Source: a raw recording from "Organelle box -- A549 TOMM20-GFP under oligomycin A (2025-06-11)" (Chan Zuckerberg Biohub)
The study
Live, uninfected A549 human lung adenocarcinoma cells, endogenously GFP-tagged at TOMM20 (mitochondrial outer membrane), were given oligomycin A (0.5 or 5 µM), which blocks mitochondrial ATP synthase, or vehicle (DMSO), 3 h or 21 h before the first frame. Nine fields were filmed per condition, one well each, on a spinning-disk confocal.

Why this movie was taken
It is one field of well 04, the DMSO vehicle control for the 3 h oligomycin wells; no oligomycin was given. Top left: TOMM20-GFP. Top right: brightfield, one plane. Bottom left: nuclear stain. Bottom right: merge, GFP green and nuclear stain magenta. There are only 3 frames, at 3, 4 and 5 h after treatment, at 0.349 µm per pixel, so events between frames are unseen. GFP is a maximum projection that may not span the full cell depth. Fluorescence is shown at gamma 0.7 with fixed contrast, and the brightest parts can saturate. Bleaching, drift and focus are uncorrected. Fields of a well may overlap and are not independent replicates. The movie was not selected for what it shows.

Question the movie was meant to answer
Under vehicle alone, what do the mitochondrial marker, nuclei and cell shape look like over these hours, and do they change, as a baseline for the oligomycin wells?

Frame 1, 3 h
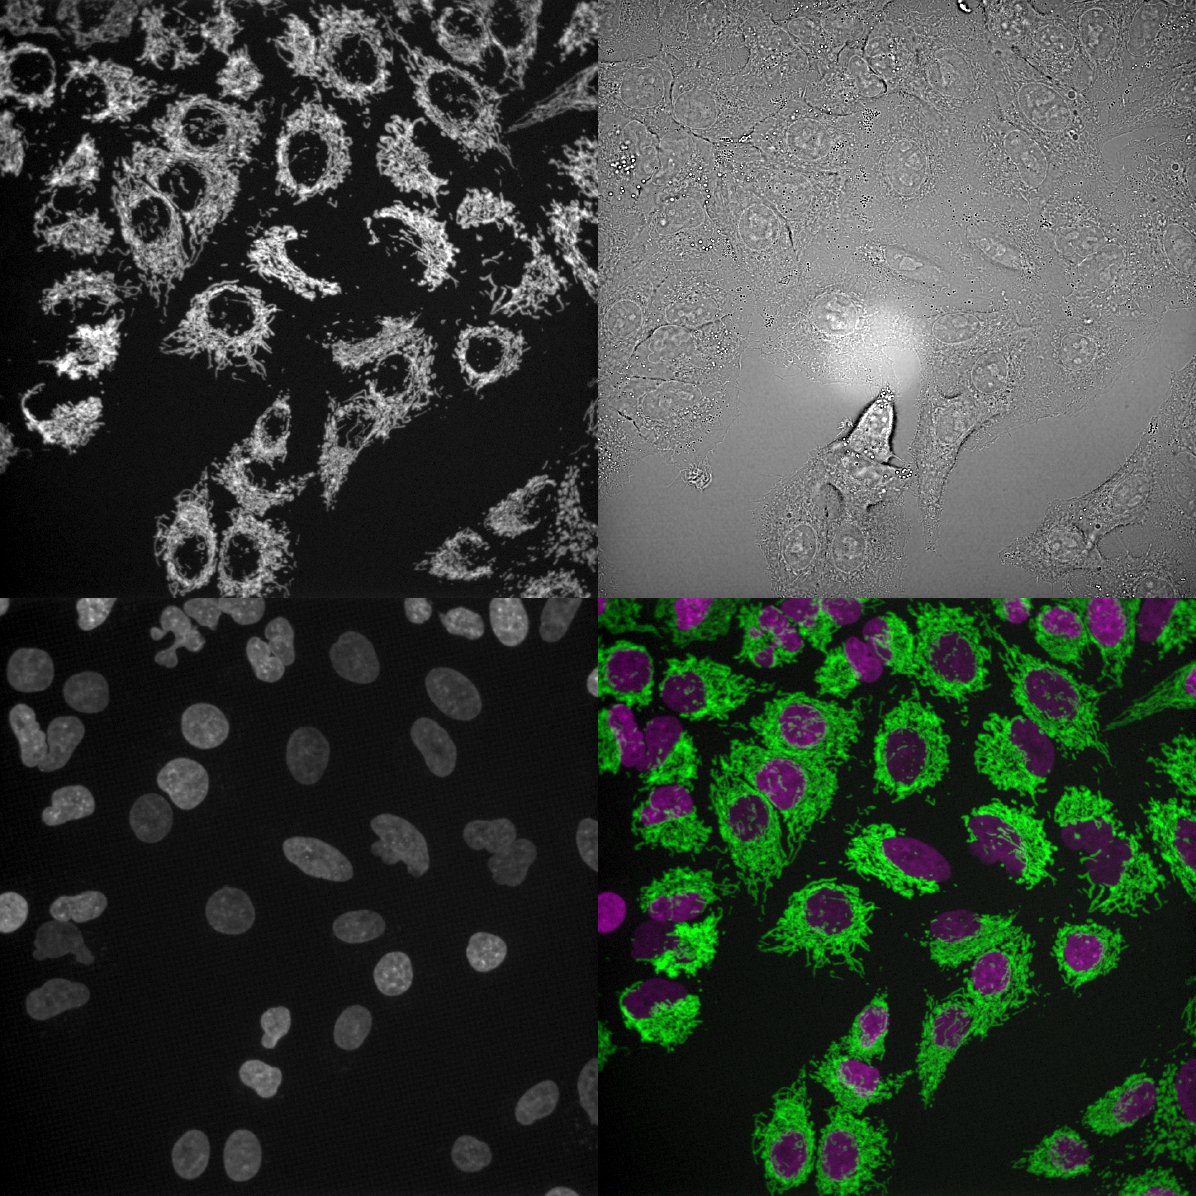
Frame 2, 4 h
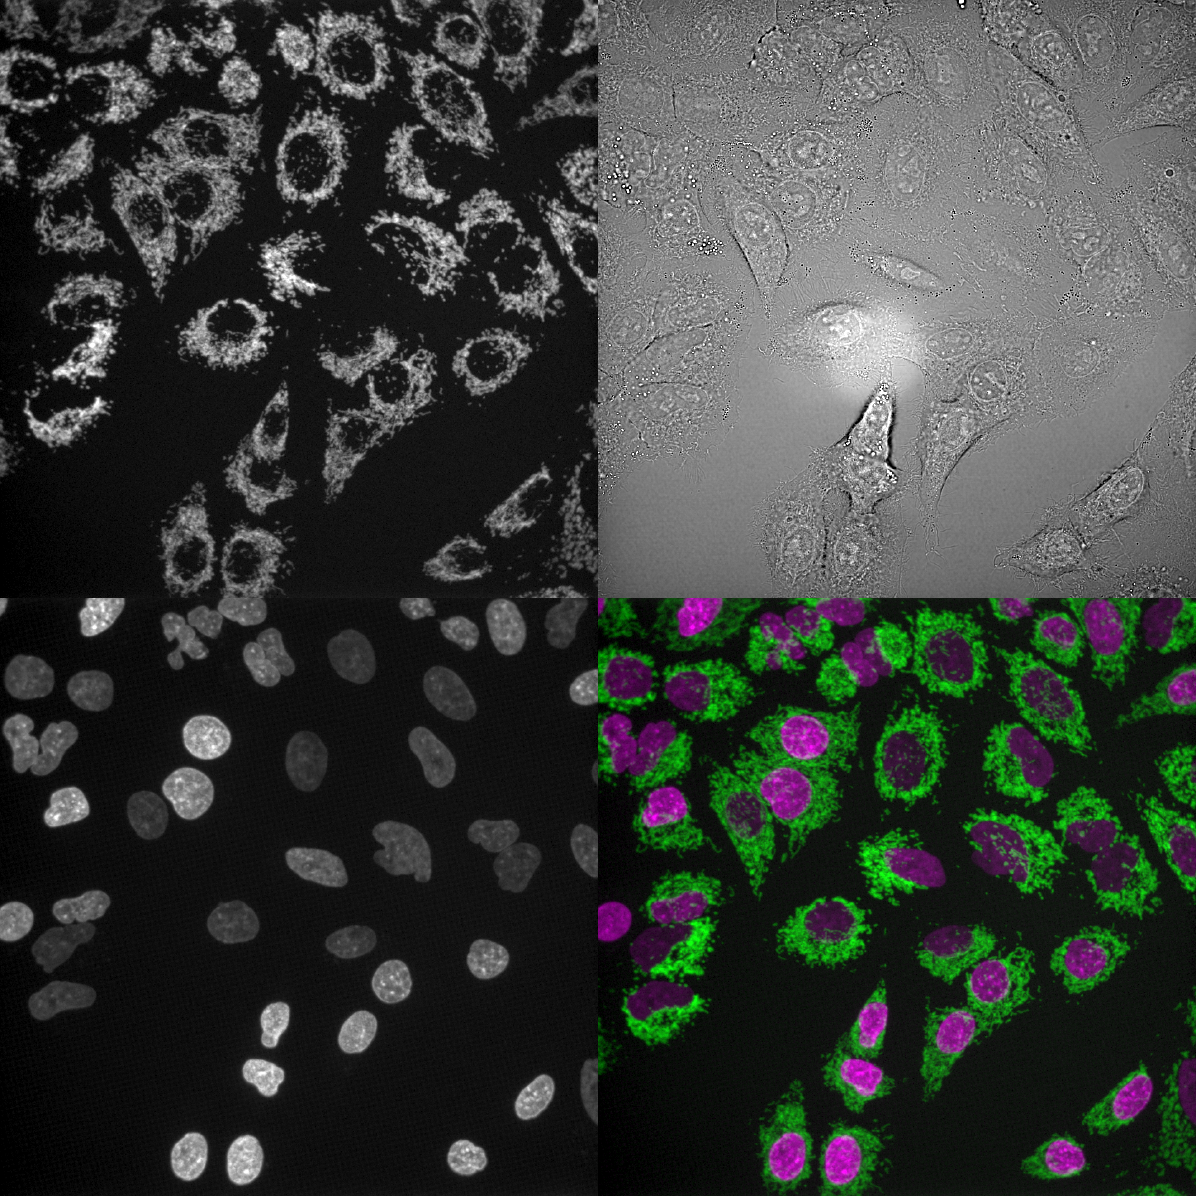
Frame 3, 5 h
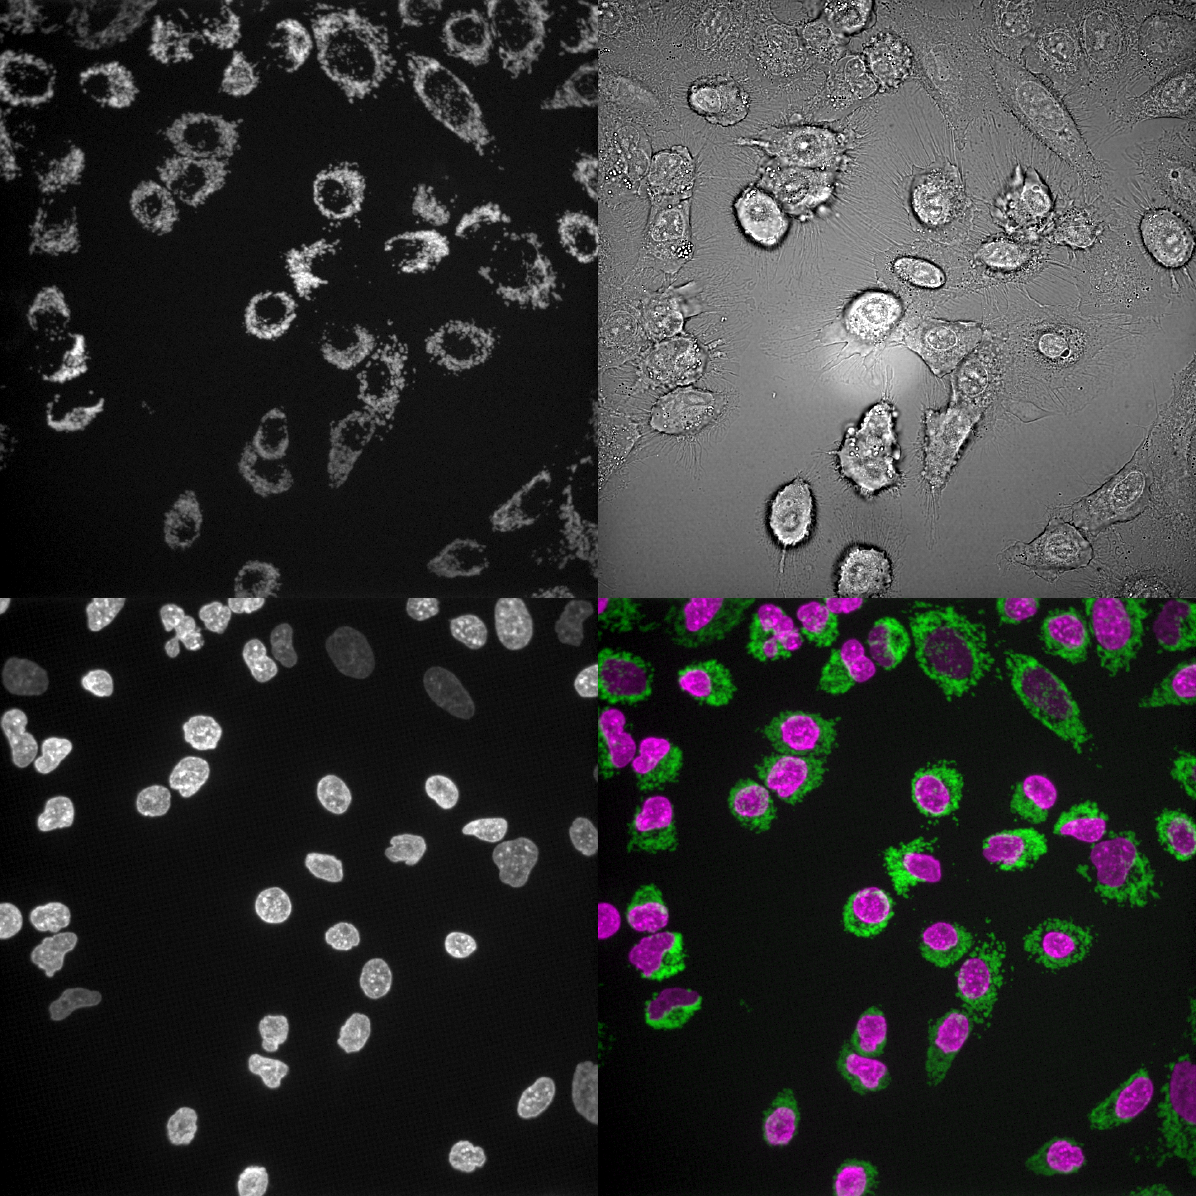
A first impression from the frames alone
Nuclear stain rises in an asynchronous, switch-like way and in patches of neighbours, before nuclei shrink. Seen: at 4 h some nuclei are far brighter at nearly unchanged size while others barely change; by 5 h most of the latter are bright too. Known: many live DNA dyes are limited by entry and by ATP-dependent efflux. Inference: each cell may cross a threshold at its own time, such as efflux failure, membrane leak or more accessible chromatin, so the dye may report cell state rather than DNA content. Patches could reflect local environment, clonal origin or uneven dye delivery. Three time points cannot prove a true switch.

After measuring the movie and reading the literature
Nuclear dye can jump before the nucleus shrinks
In vehicle-treated lung cancer cells, 9 of 30 tracked nuclei in one field took on two to four times more live DNA-dye signal within an hour while keeping their size, and shrank only afterwards; why is untested, though loss of the cell's ability to keep dye out is the simplest idea.

What is missing comes first. No inhibitor, membrane-impermeant dye, z stack or minute-scale frame exists here, so cause and a true switch are untested. Hourly ratios form two groups clearly only in the main field; four of five other movies favour one group.

What is seen is narrower and sturdy. In this vehicle field, 9 of 30 hand-linked nuclei gained more than 1.8-fold integrated stain from 3 to 4 h (median 2.9), against a median 1.09 in the rest. The first mask exaggerated the area of bright nuclei, so I remeasured at half of each nucleus's own level: area stayed 0.91-1.09 and all nine kept their rise. They shrank in the next hour; setting aside one edge-touching nucleus, 8 of 8 did. Across six movies, 14 of 14 rises in the first hour occurred without area loss. The order is not universal: later, 6 of 10 main-field risers shrank in the same hour, and three nuclei ended small with little rise.

The asynchronous rise repeats in two of two sibling fields (14/30 and 10/32 by 5 h), but their early wave is nearly absent (1/30, 0/32). Neighbour patches survive detrending weakly in the main field and one sibling, and not in four other movies. An image-row gradient, possibly light dose, may explain much of the patch.

Projection matters. The nuclear image may be a plane or a partial projection. Thickening of individual nuclei could change collected signal, including the fall in integrated stain in all nine risers after 4 h. Touching neighbours with 2.5-, 1.8- and 1.0-fold changes argue only against a field-wide focus, exposure or display change.

The simplest account is stress-linked loss of dye exclusion. A549 cells vary in ABCG2-driven Hoechst loading (PMC5113006), and loss of ATP abolishes exclusion elsewhere (PMC3206937). Oligomycin fields begin brighter (340, 420 against 162-206), and at 5 µM 0/21 rise although 18/21 shrink at 4-5 h. That shows shrinkage alone need not raise the signal; with one well per dose it does not show efflux failure. Against the account, start level does not predict the early rise, the apparent greater gain of dim nuclei fails a shuffle test, and the GFP association is absent in four movies and reversed in one.

The record names no dye and has no paper. The principle is known; the tracked order was not found in passages read. The practical point is that, in these fields, live nuclear intensity is not a stable measure of DNA content and this vehicle field is not a quiet baseline.

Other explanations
1. Membrane leak (15-20%): admits dye too. Early risers keep size and several remain spread, but no impermeant dye was used.
2. Chromatin or dye-environment change (about 10%): possible contribution; nothing here separates it from dye entry.
3. Geometry, z coverage or focus (about 10% alone): the record does not say whether the nuclear image is a projection. A thickening nucleus in a plane or short projection could gain or lose collected signal, and could explain the later fall. Unequal touching neighbours oppose a global focus change, not cell-by-cell thickening. It cannot be run out without z stacks.
4. Extra light dose or uneven dye (about 10% as sole cause; plausible as trigger): early rise follows image row (main rho 0.59; 0.5 µM field 0.66), and main GFP loss is greatest in the bottom two row bins (0.53, 0.61 against 0.67-0.88). The 0.5 µM patch vanishes on detrending (0.55 to 0.09).
5. DNA replication: rejected by 3-4x in an hour.
6. Exposure or display change: opposed by constant background and unchanged neighbours.
7. Mask inflation: tested; area rise disappears but intensity rise remains in 9/9.

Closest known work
NEAREST, PMC5113006 (passages opened): same cell line; cell-to-cell Hoechst variation from ABCG2 efflux, dynamic and not clonal. It uses flow cytometry with an inhibitor; left as new is the tracked order in these fields, dye gain then nuclear shrinkage.
PMC3206937 (passages opened): glycolysis block lowers ATP and abolishes Hoechst exclusion; other lines, no time-lapse.
PMC6123973 (passages opened): efflux causes small live-intensity fluctuations; no 2-4x jump in H322 cells.
PMC11468280 (passages opened): Hoechst dose and light toxicity; no stain jump in passages read.
PMC3599614 (passages opened): Hoechst neurons viable for 6 h; no stain jump in passages read.
PMC4496231 (abstract opening only): cells can be committed to death before losing dye exclusion.
Brighter Hoechst in early apoptosis is recalled, not verified in an opened paper.

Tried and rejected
Automatic main-field linking gave 22 tracks with mislinks (21-fold ratio) and was replaced by hand links; nuclei 13, 27, 28 less certain, 24 and 31 touch an edge. The 1.8x cut was chosen after seeing values. Withdrawn: dim-gain-most (fails shuffle), general bimodality, general neighbour patches, general GFP link, and my earlier statement of an intensity filter. Also against tidy rise-then-shrink: 4-5 h rise correlates positively with area in other3, other5 and other8 (0.79, 0.85, 0.64), which can partly be mask coupling. Risers had smaller nuclei at start (1476 vs 1774 px, p=0.019). Tile overlap matching gave inconsistent offsets and had no positive control.

